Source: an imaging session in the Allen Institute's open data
# After the first drop of water, the wrong neurons woke

A mouse could earn water by driving one chosen neuron in its motor cortex. In 24 minutes that neuron never became more active, and the mouse never got better. Yet the cortex around it changed sharply. Within 16 seconds of the first reward, three other cells began to fire large, repeated bursts. They kept this up for the rest of the session, although their activity earned nothing.

The bursts rode on something that had been there all along: a wave of activity that lit the whole sampled population every 1.8 seconds or so. This rhythm ran on through the start and the failure of trials, and it paced most movements of the water spout. Water stopped it for about five seconds. The session thus shows a patch of cortex whose largest signals followed its own rhythm and the arrival of water, while the one cell that mattered stayed nearly quiet.

## The circuit and the task

The cells are excitatory neurons in upper layer 2/3 of primary motor cortex, 125 µm deep, in a head-fixed female mouse aged seven and a half months. They carry the slow calcium indicator GCaMP6s, which brightens after spikes. Twenty-five hand-picked cells were followed at 19 frames per second through four minutes of rest and then 96 trials. Activity is given as percent brightening above a cell's quiet level, the brightness it exceeded for four-fifths of the task. Each measurement also includes light from the surrounding mesh of axons and dendrites, the neuropil.

One cell, the conditioned neuron, controlled a motorised spout. Each trial began with the spout withdrawing and a tone. When the cell's brightness exceeded a threshold, the spout stepped closer. Nine steps, about 6 mm, within ten seconds let the mouse lick for water. The cell's brightness peaked about 0.1 s before each step in every quarter of the session, so neural and behavioural times agree.

Mice usually learn this quickly. In the study describing the task, a new neuron was chosen each day, deliberately one with little response to the start of a trial. Its activity roughly doubled within 40 trials, while most of its neighbours changed little (Daie and colleagues, bioRxiv, 2026). Here the chosen cell stayed flat and a few neighbours changed instead. All other numbers below come from this one session unless a source is named.

## 1. The whole population pulses at about 0.6 Hz

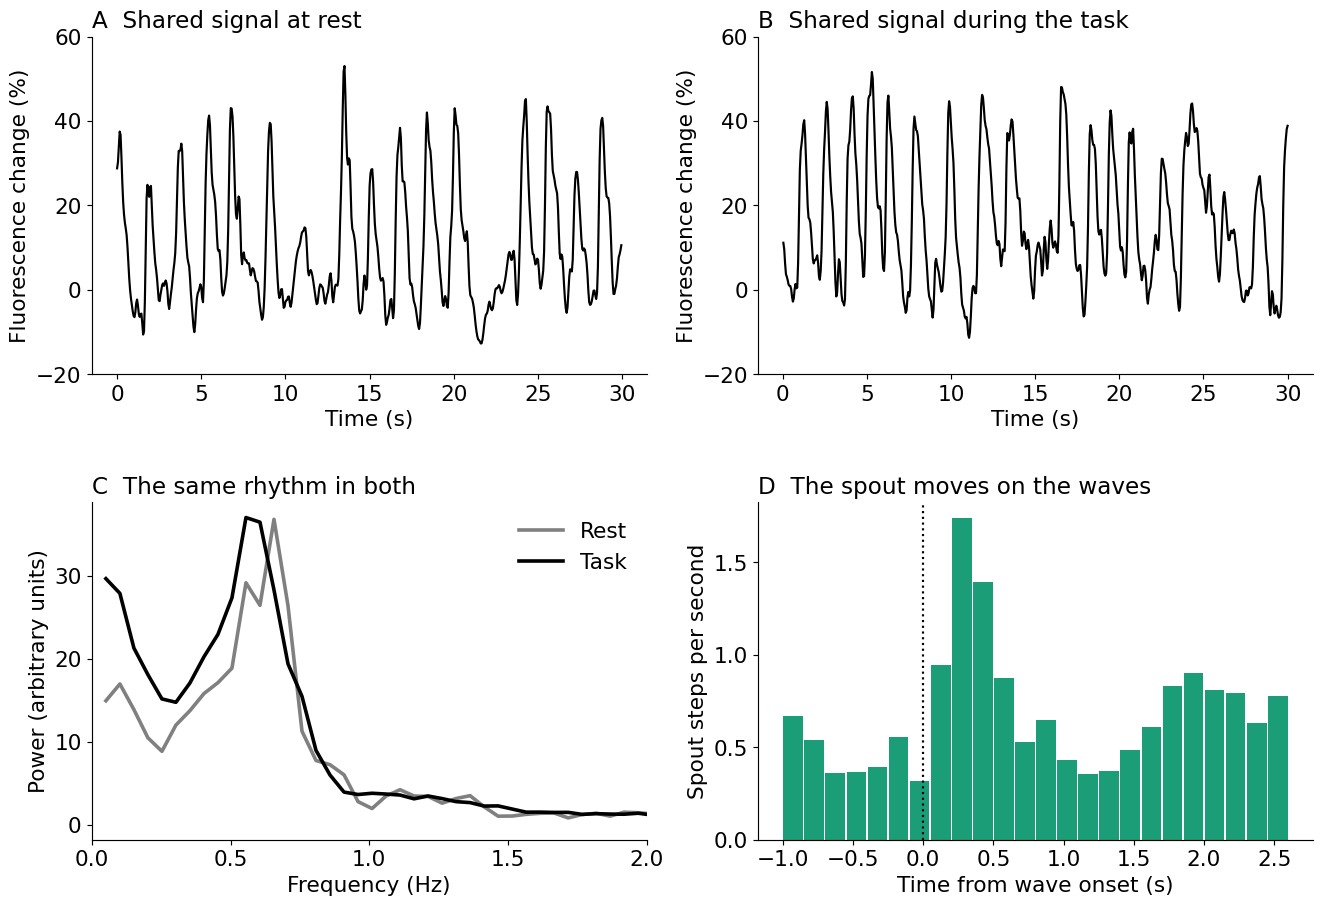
The shared signal in the figure is the median brightness of 21 cells, leaving out the conditioned neuron and the three that switched on. It rose abruptly and fell back 627 times during the task. A typical wave was 33% high and 0.6 s wide, and followed the previous one by 1.8 s. All 25 cells brightened with it, and two separate halves of the population reported much the same signal (correlation 0.76).

The task did not create this rhythm. Counting its pauses, it produced 25 waves per minute at rest and 26 during the task, and the waves were the same height in both. The tone did not reset it: a wave began within a quarter second of the tone on 24% of trials, against 22% by chance.

Measured brain movement explained only about 1% of the shared signal's variance, although movement was sampled only about once a second. Indeed, the rhythm weakened when the brain moved most. During a half-minute of unusually large depth shifts early in the task, the waves became small and half as frequent.

In most cells the wave is probably largely neuropil light, a readout of synchronous activity in nearby axons and dendrites. Its source is open. It could be a slow alternation of active and quiet cortical states, or it could accompany a repeated small body movement. It could also be abnormal. Some related indicator mouse lines show large, brief, epilepsy-like events at 0.1–0.5 per second (Steinmetz and colleagues, eNeuro, 2017), a range that includes the average rate here. Only an electrical recording could settle that.

## 2. Three cells join the rhythm after the first reward

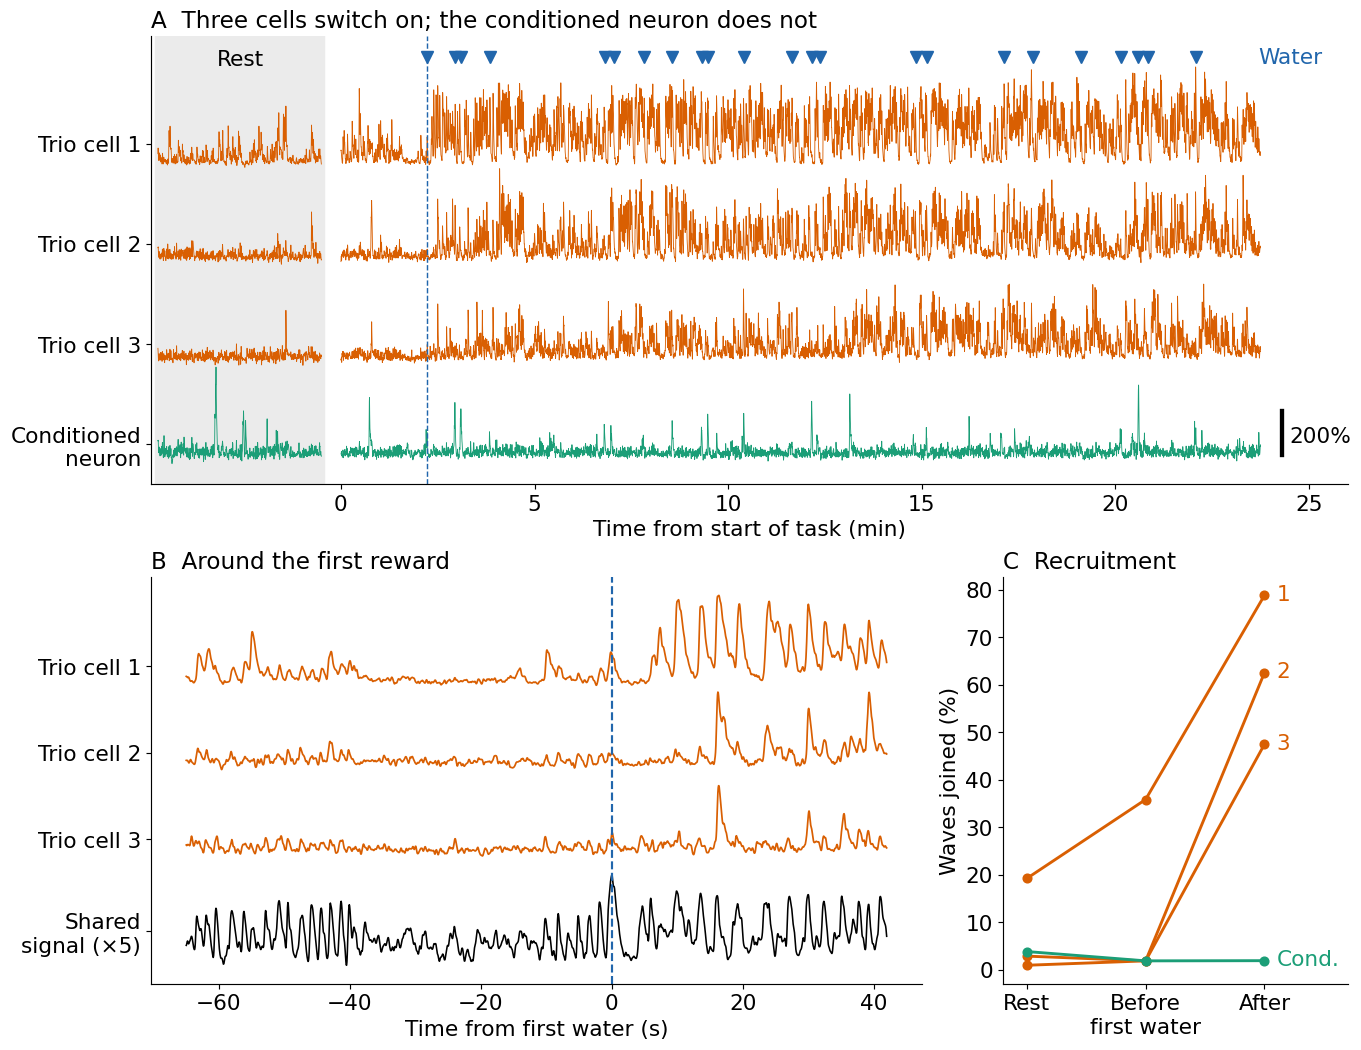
The first water came on trial nine, 134 s into the task. Six seconds later one cell began a train of large bursts. Two more joined it at 16 s. The mean activity of this trio rose from 3% before the first reward to 79% afterwards (28% to 122% if measured from the dimmer floor they had before it). On 86 of the remaining 87 trials it exceeded its highest level in the first nine. The median rise among the 21 other neighbours was 8 percentage points.

Two of the three had been almost silent. Each added a burst of its own to only 2% of waves before the reward, and to 63% and 47% afterwards. The cell that led the switch already joined 19% of waves at rest and 36% in the early trials, and went on to join 79%. A fourth cell followed more weakly, going from none to 29%. The change was not complete at once: the slowest member of the trio more than doubled its activity again by the second half of the session.

The waves themselves hardly changed. They were 31% high before the reward and 33% after, and came 24 and 27 times per minute. What changed was which cells answered them. Between 86% and 92% of each trio cell's bursts began within 0.6 s of a wave's onset, against 31% by chance. They rose 0.15–0.2 s behind the wave, part of which may reflect slower calcium signals in cell bodies.

Drift is an unlikely explanation. The tissue sat within 1 µm of the same position just before and just after the switch, and the trio stayed active through a later 7 µm shift. The three share almost no frame-to-frame noise, so they are not one outline measured three times, though separate parts of one neuron cannot be excluded.

A probable mechanism is a sustained rise in excitability or background input that lets an existing rhythmic drive push these cells past spike threshold. Reward could do this through arousal, or by prompting a new posture or movement. But there was only one first reward, and the half-minute of brain movement ended just seven seconds before it. The timing is striking, but it does not prove that water was the cause.

## 3. The trio's activity earns nothing, and the conditioned neuron does not learn

The mouse succeeded on 23 of 96 trials: seven, nine and seven in successive thirds of the session. The conditioned neuron averaged 19%, 16% and 19% over the same period, against 22% at rest. It produced 39 bursts that stood clearly above the shared signal, or 1.6 per minute, compared with 2.8 per minute in the short rest period. It joined 2% of waves both before and after the first reward.

The trio offered it no help. With the shared signal set aside, each trio cell's correlation with the conditioned neuron lay between −0.05 and 0.01. The trio averaged 86% on successful trials and 86% on failed ones. It was just as active in the gaps after failed trials (84%), when the spout could not be advanced.

The trio did show one hint of sensitivity to outcome. It was more active early in trials that followed a reward than in trials that followed a failure (108% against 77%). This difference is only modestly supported, and could be a rebound from the pause described below.

One guess is that water prompted the mouse to resume a habit that had paid on earlier days, when other cells may have controlled the spout. The speed of the switch fits recall better than new learning. This animal's training history is not part of the record, however, and a general change of state would look much the same.

## 4. Waves bring the spout halfway, and rare bursts make the difference

The spout moved far more often than the conditioned neuron burst. Of its 588 steps, 73% occurred more than half a second from any clear burst. These steps were not random: 69% of them fell when the shared signal was in its top third, against 32% expected. Overall, stepping rose from about 0.3 per second at a wave's onset to 1.7 per second a third of a second later (first figure, panel D).

The reason lies in the sizes involved. The threshold stood 58% above the cell's quiet level. An average wave added 26%, and the noise in a single frame was about 25%. A wave plus a flicker of noise was therefore enough to move the spout, although small spike signals may also have contributed. Even failed trials collected a median of five of the nine steps needed.

Reward still depended on the cell itself. A clear burst occurred in 21 of the 23 successful trials, but in only 9 of the 73 failures. It coincided with the final step in 14 successes, and came earlier in the other seven.

The mouse thus received two different lessons. Water reported the conditioned neuron fairly faithfully, but came only about once a minute. The spout's approach was much more frequent, and mostly reported the population rhythm. It is a guess, but a natural one, that such feedback would favour anything that coincides with the waves, as the trio's bursts did, and give little guidance towards the right cell.

## 5. Water stops the rhythm for longer than the licking lasts

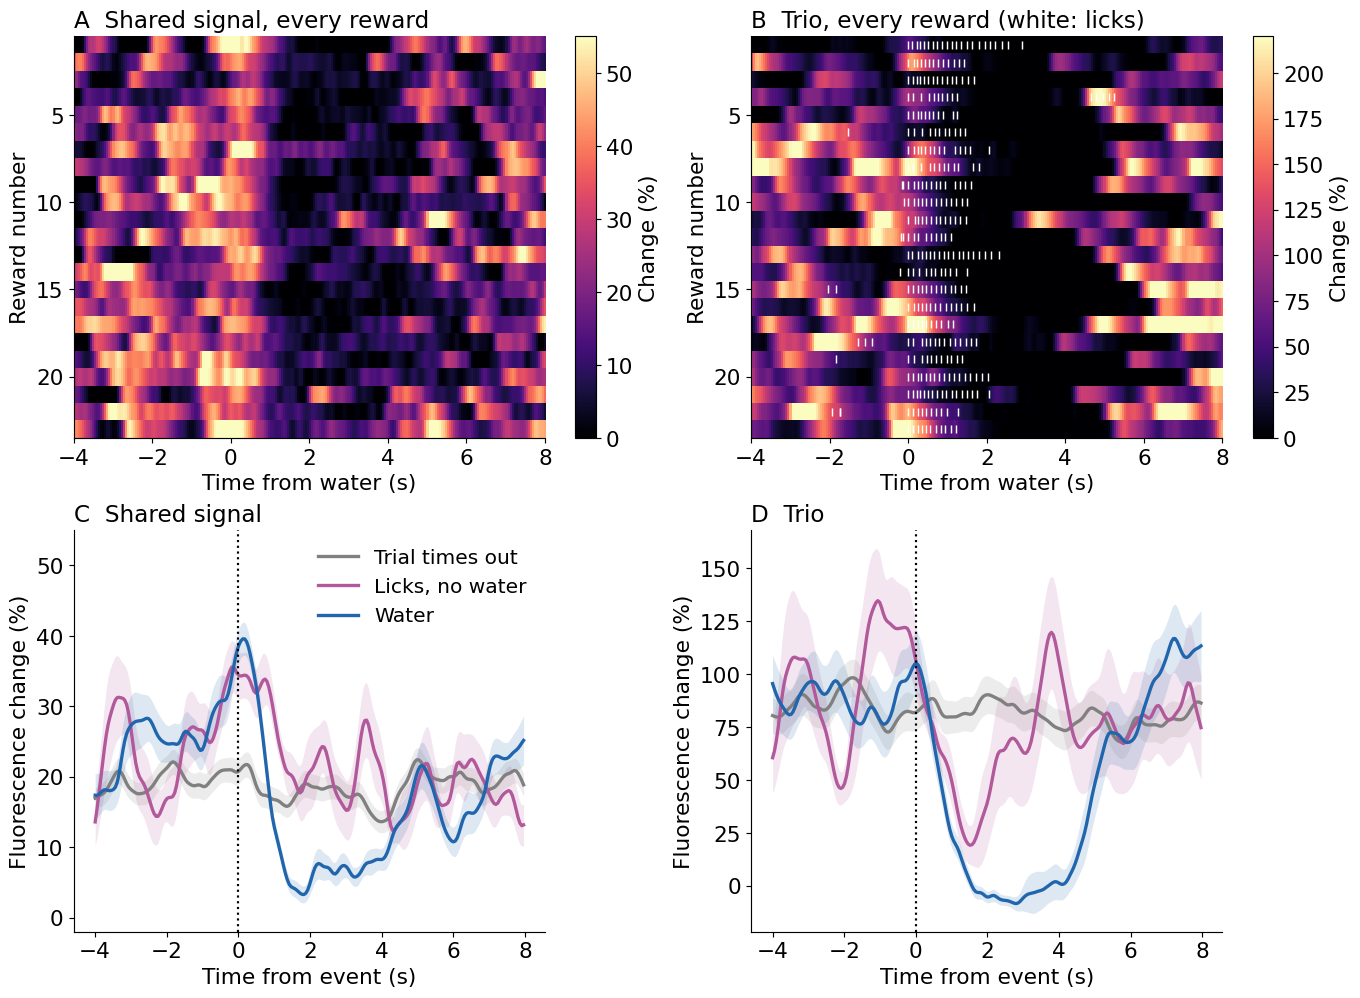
After a last crest around the moment of reward, the population went quiet. In a three-second window beginning just after water, waves fell from 26 per minute to fewer than 3. That window held no wave at all after 20 of 23 rewards, compared with 8% of failed trials. The next wave came a median of 4.8 s after water, against 1.8 s after a failure.

Nineteen of the 25 cells dimmed reliably, many probably because their neuropil did. The trio fell all the way back to its quiet level after 21 of the 22 rewards that followed its awakening. It resumed at a median of 5.1 s, about two seconds before the next tone, so the tone did not restart it. Licks on the spout had ended at a median of 1.5 s, and longer licking did not reliably predict a longer pause.

The pause was not exhaustion after a big wave. The 23 largest unrewarded waves were taller than those at reward, and the rhythm continued undiminished after them. Nor was it the end of the trial, since running out of time left both the rhythm and the trio untouched. The rig also scheduled a light pulse after every trial, which may or may not have been delivered. Its slot ended about when the waves returned, but the pause began before it and was absent after failures.

Licking may explain part of the pause. In nine bouts of licking that brought no water, the trio dipped to 29% from its usual 79%. The rhythm skipped a beat too. The shared signal stayed high for about a second, but only one new wave began in the first 1.5 s of all nine bouts together, against about six expected. On average, waves and trio were both back within about three seconds. These dry bouts were short, with two to six licks against a typical 13 for water, so they do not fully separate water from the act of drinking.

The likeliest reading is that licking and drinking put this cortex in a different state, which withdraws or inhibits the rhythmic drive, and that the trio falls silent when that drive stops. Swallowing and mouth movements could sustain that state after the tongue leaves the spout.

## 6. A few other cells mark the events of the trial

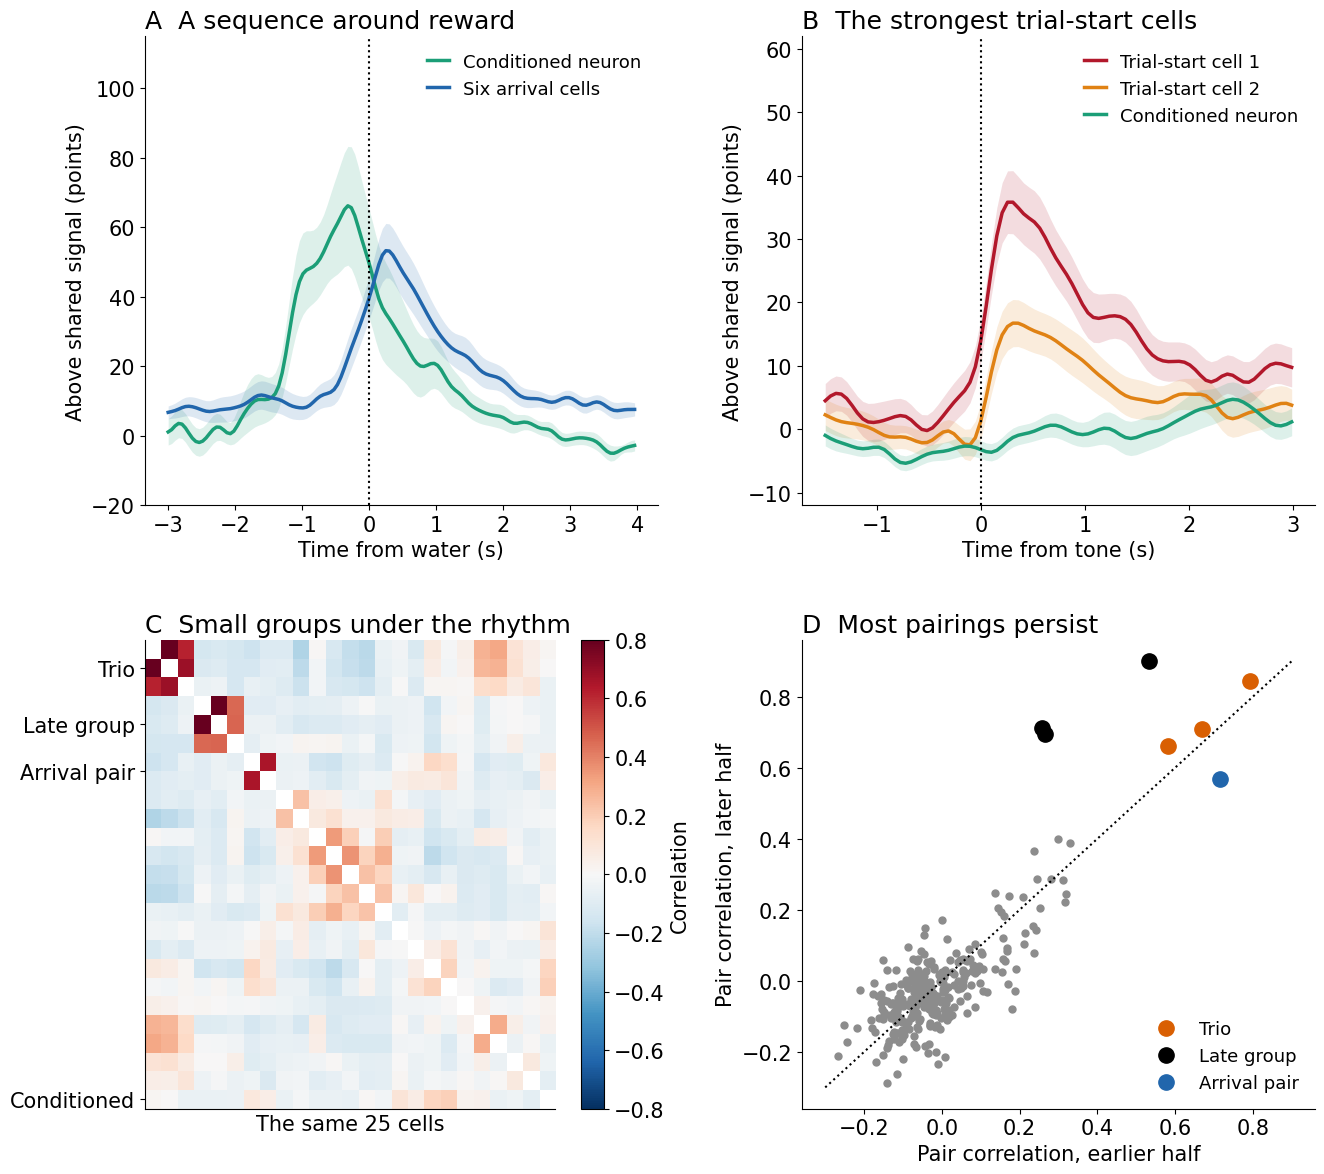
Beneath the rhythm, a short sequence surrounded each reward on average. The conditioned neuron peaked 0.3 s before water, as the task requires. Six other cells rose above the shared signal as the spout arrived, and together peaked 0.25 s after water. They began to rise before the water did, so the approaching spout or the launch of the tongue is a more likely trigger than taste. The figure flatters them somewhat: the six best cells rose by about 25 points on rewards that were not used to pick them.

These arrival cells were individually unreliable. Each responded to only 6–10 of the 23 rewards, and a typical reward recruited two of the six. Their preferences were nonetheless fairly stable: across the 21 neighbours outside the trio, responses to the first 12 rewards predicted responses to the last 11 (correlation 0.67). Each cell seems to have a lasting bias, and the details of a given approach may decide which ones fire.

Three cells responded at the start of the trial, by 30, 15 and 10 points above the shared signal. The strongest peaked a quarter second after the tone and stayed responsive throughout (37, 26 and 26 points by thirds). The spout withdraws just before the tone, so either event could drive them. The conditioned neuron gained only 3 points, as expected if it was chosen for its weak response. The start of a trial therefore reached this patch of cortex, but never came to drive the conditioned neuron.

Two cells sometimes ran against the population. One was strongly active during the pause after 8 of the first 14 rewards, but after none of the last nine. On average it was not reliably brighter then than just before water, so its link to drinking is uncertain. Another averaged 171% during the half-minute when the brain moved and the rhythm weakened, against 20% otherwise. It may be tuned to a body movement, but a single episode cannot exclude an effect of shifting focus.

## 7. Small, persistent groups lie under the common rhythm

With the shared signal set aside, most cells had little in common (last figure, panels C and D). Only 7 of 300 pairs correlated above 0.4, a level twice the highest seen when traces were shifted in time. Those seven pairs formed three separate groups: the trio (0.62–0.82), two of the arrival cells (0.65), and another set of three that grew prominent late in the session.

The pattern of pairings held from the earlier half of the rewarded period to the later half (correlation 0.81), and was partly visible at rest (0.49). The trio's members were already weakly correlated at rest (0.14–0.35), which suggests that the switch amplified an existing group. The late group was the main exception to stability. Its correlations climbed from 0.25–0.53 to 0.68–0.90, as two of its members became more active. Shared inputs, mutual connections or one neuron's branches crossing several outlines could produce such groups, and correlations cannot tell these apart.

The conditioned neuron belonged to none of them, but neither did 16 other cells. Its closest partner correlated at only 0.19.

## What the session suggests

This cortex was capable of fast, large and selective change, and it registered both the start of a trial and its reward. What it failed to do was direct that change at the conditioned neuron. That cell burst rarely and had no strong partner among those sampled, while the spout's movement mostly reflected the population around it. Its weak response to the tone is a poor explanation, since mice in the published study learned with just such cells.

Rare bursts, isolation or misleading feedback could each have blocked learning, and 25 chosen cells in one mouse cannot say which did. The broader hypothesis is that reward first recruits groups of cells that the animal can already engage, and that quick learning depends on whether the chosen neuron is connected to one of them.

